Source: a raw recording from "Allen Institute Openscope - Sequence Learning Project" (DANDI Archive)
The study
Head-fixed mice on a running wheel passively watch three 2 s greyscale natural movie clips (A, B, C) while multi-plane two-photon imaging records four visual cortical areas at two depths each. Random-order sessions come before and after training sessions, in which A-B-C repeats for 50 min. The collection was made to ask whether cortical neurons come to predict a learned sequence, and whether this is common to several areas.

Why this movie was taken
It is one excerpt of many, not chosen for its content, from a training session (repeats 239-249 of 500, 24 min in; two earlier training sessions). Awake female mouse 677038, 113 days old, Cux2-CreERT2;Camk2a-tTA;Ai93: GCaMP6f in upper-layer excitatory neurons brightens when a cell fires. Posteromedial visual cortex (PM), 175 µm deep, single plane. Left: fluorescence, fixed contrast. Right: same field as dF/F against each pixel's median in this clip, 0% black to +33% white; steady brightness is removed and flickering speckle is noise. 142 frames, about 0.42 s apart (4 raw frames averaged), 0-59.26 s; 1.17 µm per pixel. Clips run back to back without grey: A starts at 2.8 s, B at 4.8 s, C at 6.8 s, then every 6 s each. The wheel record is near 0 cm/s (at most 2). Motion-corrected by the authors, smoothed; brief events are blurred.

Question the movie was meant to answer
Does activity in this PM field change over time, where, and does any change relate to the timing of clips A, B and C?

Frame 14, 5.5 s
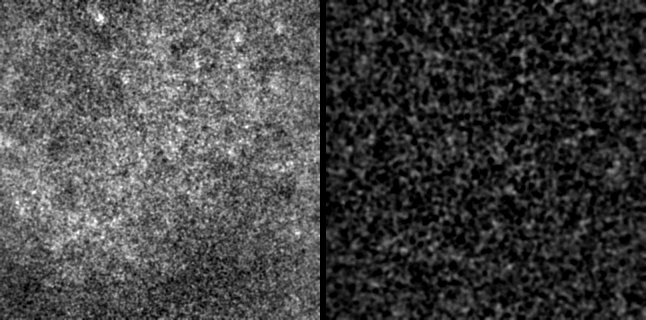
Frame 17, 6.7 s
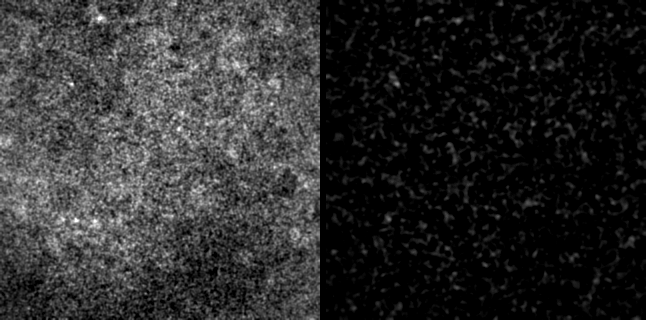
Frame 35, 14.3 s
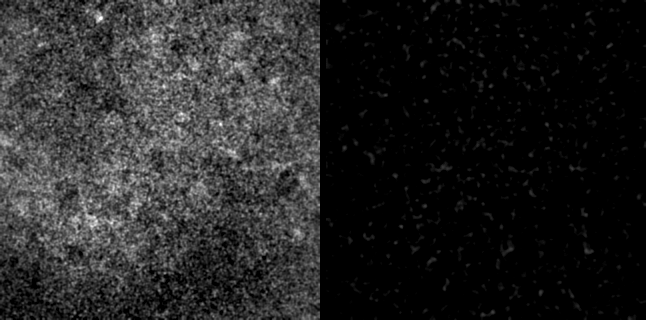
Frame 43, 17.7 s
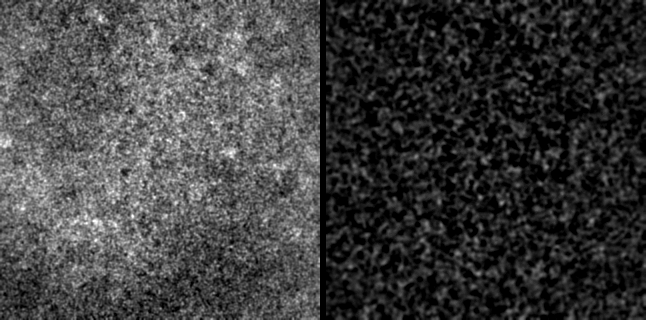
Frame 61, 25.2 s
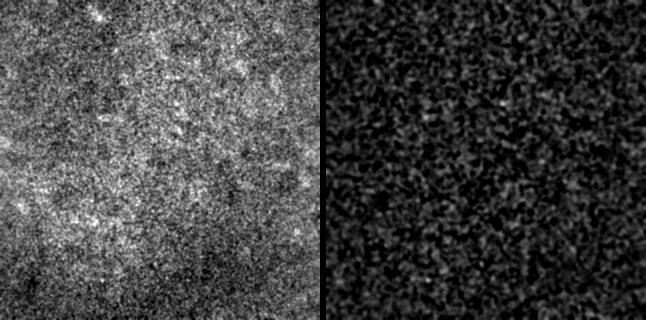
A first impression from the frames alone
The frame clock slips against the six-second cycle, so repeats narrow the burst onset to well under one frame. Six seconds is about 14.3 frames, so each repeat samples a slightly different phase. First bright frames fall about 0.24, 0.13, -0.03 and -0.15 s from B onset, an apparent drift that sampling alone can produce. If latency is constant and labels mark frame starts, the overlapping windows put onset near 0.13-0.27 s after B using the three strong bursts, or 0.24-0.27 s if the weak 5.0 s event is included. That is a plausible visual response to B. If labels mark frame centres, everything moves about 0.2 s earlier, to roughly B onset, too early for an ordinary B response. The choice between response and anticipation may therefore rest on the label convention, which raw frames could settle. This is inference with rounded clip times and an assumed constant latency.

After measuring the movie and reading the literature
A clip-locked neuron whose timing cannot be pinned
One neuron in a mouse's posteromedial visual cortex fires unreliably, but when it does it tends to fire near the change from film clip A to clip B; its delay cannot be fixed from this movie, and the probable same neuron already favoured clip B on the first training day.

The test that would decide between response and anticipation, clip A followed by something other than B with this cell in focus, could not be run: in the random-order movie the cell is dim and silent (0 of 5 B onsets). What follows is limited by that.

A soma near the top of this PM field bursts strongly near 3 of 10 changes from A to B, weakly at one or two more, and once clearly at a C onset; it never passes threshold at A (0 of 9). The first bright frames are as the reader listed, and the phase does slip. Locking to the cycle beats shuffles (p 0.002-0.017), though the cell was chosen for it.

The latency inference needs correction. The soma is saturated in the strong frames, so I used mostly unsaturated flank pixels. Each frame averages four samples, so under start labels the last sample in frame 112 comes 0.165 s after B, and that frame already holds 36% of the next one's signal. A common latency fits best at -0.02 to +0.10 s, and 0.19 s or later fits four to six times worse. Simulated bursts are recovered late by about 0.1 s with wide scatter, so the honest range is about -0.15 to +0.10 s. The three fitted onsets agree within 0.02 s, but my simulation does not reproduce so small a scatter even without jitter, so a single latency is compatible, not proved. The averaging, clipping and 59 s excerpt produce the apparent drift and false precision; they would not create the bursts.

The reader was right that the label convention matters. A clip-locked full-field signal, inferred to be mainly monitor light, puts the first sample -0.15 s from the label (95% -0.30 to +0.05). This leans to centre labels and does not settle it.

On day 102, repeats 4-14, the registered counterpart passes threshold at 6 of 9 B, 3 of 9 C and 0 of 9 A onsets, and its B rise exceeds 60 of 60 control spots. Against this, neighbour, surround and full field explain 44% of its trace; removing them leaves locking (p 0.001) but only 2 of 9 B peaks, and the onset is no longer fixed (best -0.25 s, flat). I therefore keep early preference for B and withdraw matched timing.

An ordinary unreliable visual response is most likely (about 65%); anticipation is unlikely (about 7-8%) but not excluded. The sampling method is published (PMC6823504), and time-stable, gain-variable movie responses are known in V1 (PMC8397750). No source paper was found.

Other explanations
(a) Constant B-evoked latency of 0.13-0.27 s, as first proposed, about 12%. The lower edge is only mildly worse; 0.19 s and later fits 4-6 times worse, but the fit is imprecise.
(b) Response to the end of A rather than the start of B: included in the best explanation, and favoured if centre labels hold. Not testable here.
(c) Learned anticipation of B, about 8%. Against: B is already preferred at repeats 4-14. Weakened because the cross-day latency comparison failed on regression, and because four repeats had been seen.
(d) Chance clustering of spontaneous bursts, about 10%: 3 strong bursts only, chosen after looking; p 0.002-0.017.
(e) Stray light, neuropil or motion, about 5%. In this movie the bursts are soma-sized, survive full-field subtraction, and are missing at several Bs when the full-field signal is present. On day 102 contamination is a live concern.
Processing of the raw data: averaging four frames and slipping phase alone produce the apparent drift of first bright frames; 8-bit clipping hides the rise; the 59 s excerpt gives only 3 strong events out of 500 repeats in the session. None of these would create the bursts, but they do create the apparent narrowing.

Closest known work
Nearest, opened at passages: PMC6823504, Mano et al. 2019. Same: unlocked stimulus and frame clocks give timing finer than the frame rate, including GCaMP6s in tree shrew V1. Differs: exact sample times and many samples, both missing here. Nothing methodological is left as new.
PMC8397750 (opened at passages): V1 L2/3 responses to repeated movies are precise in time and variable in gain across weeks. Same kind of response; here it is one PM cell, and its timing across days is not established.
PMC13496207 (opened at passages): pre-stimulus ramping in naive passive mice argues against prediction. Differs: grey intervals and population analysis.
PMC10849505 (opened at passages): V1 sequence learning shifts activity towards element onset and just before transitions; ramping before the sequence was present at baseline. Differs: short V1 sequences.
PMC7576127 (not opened, abstract): hyperacuity spike timing from calcium imaging.
Left as new: only a single weakly sampled PM example.

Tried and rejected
Timing from the saturated core. First cross-day ROI, which caught the neighbouring soma, replaced by registered positions. Full-field clock from fixed-order movies alone: flat curves. Population onset phases as a clock: spread over the cycle. My first statement that the day-102 cell has 'indistinguishable timing' and hence 'no advance with training': withdrawn after regression of neighbour, surround and full field. My first count of 7 of 9 Bs on day 102: corrected to 6 of 9 at a stated 2-mad threshold (one is 211 against 212).

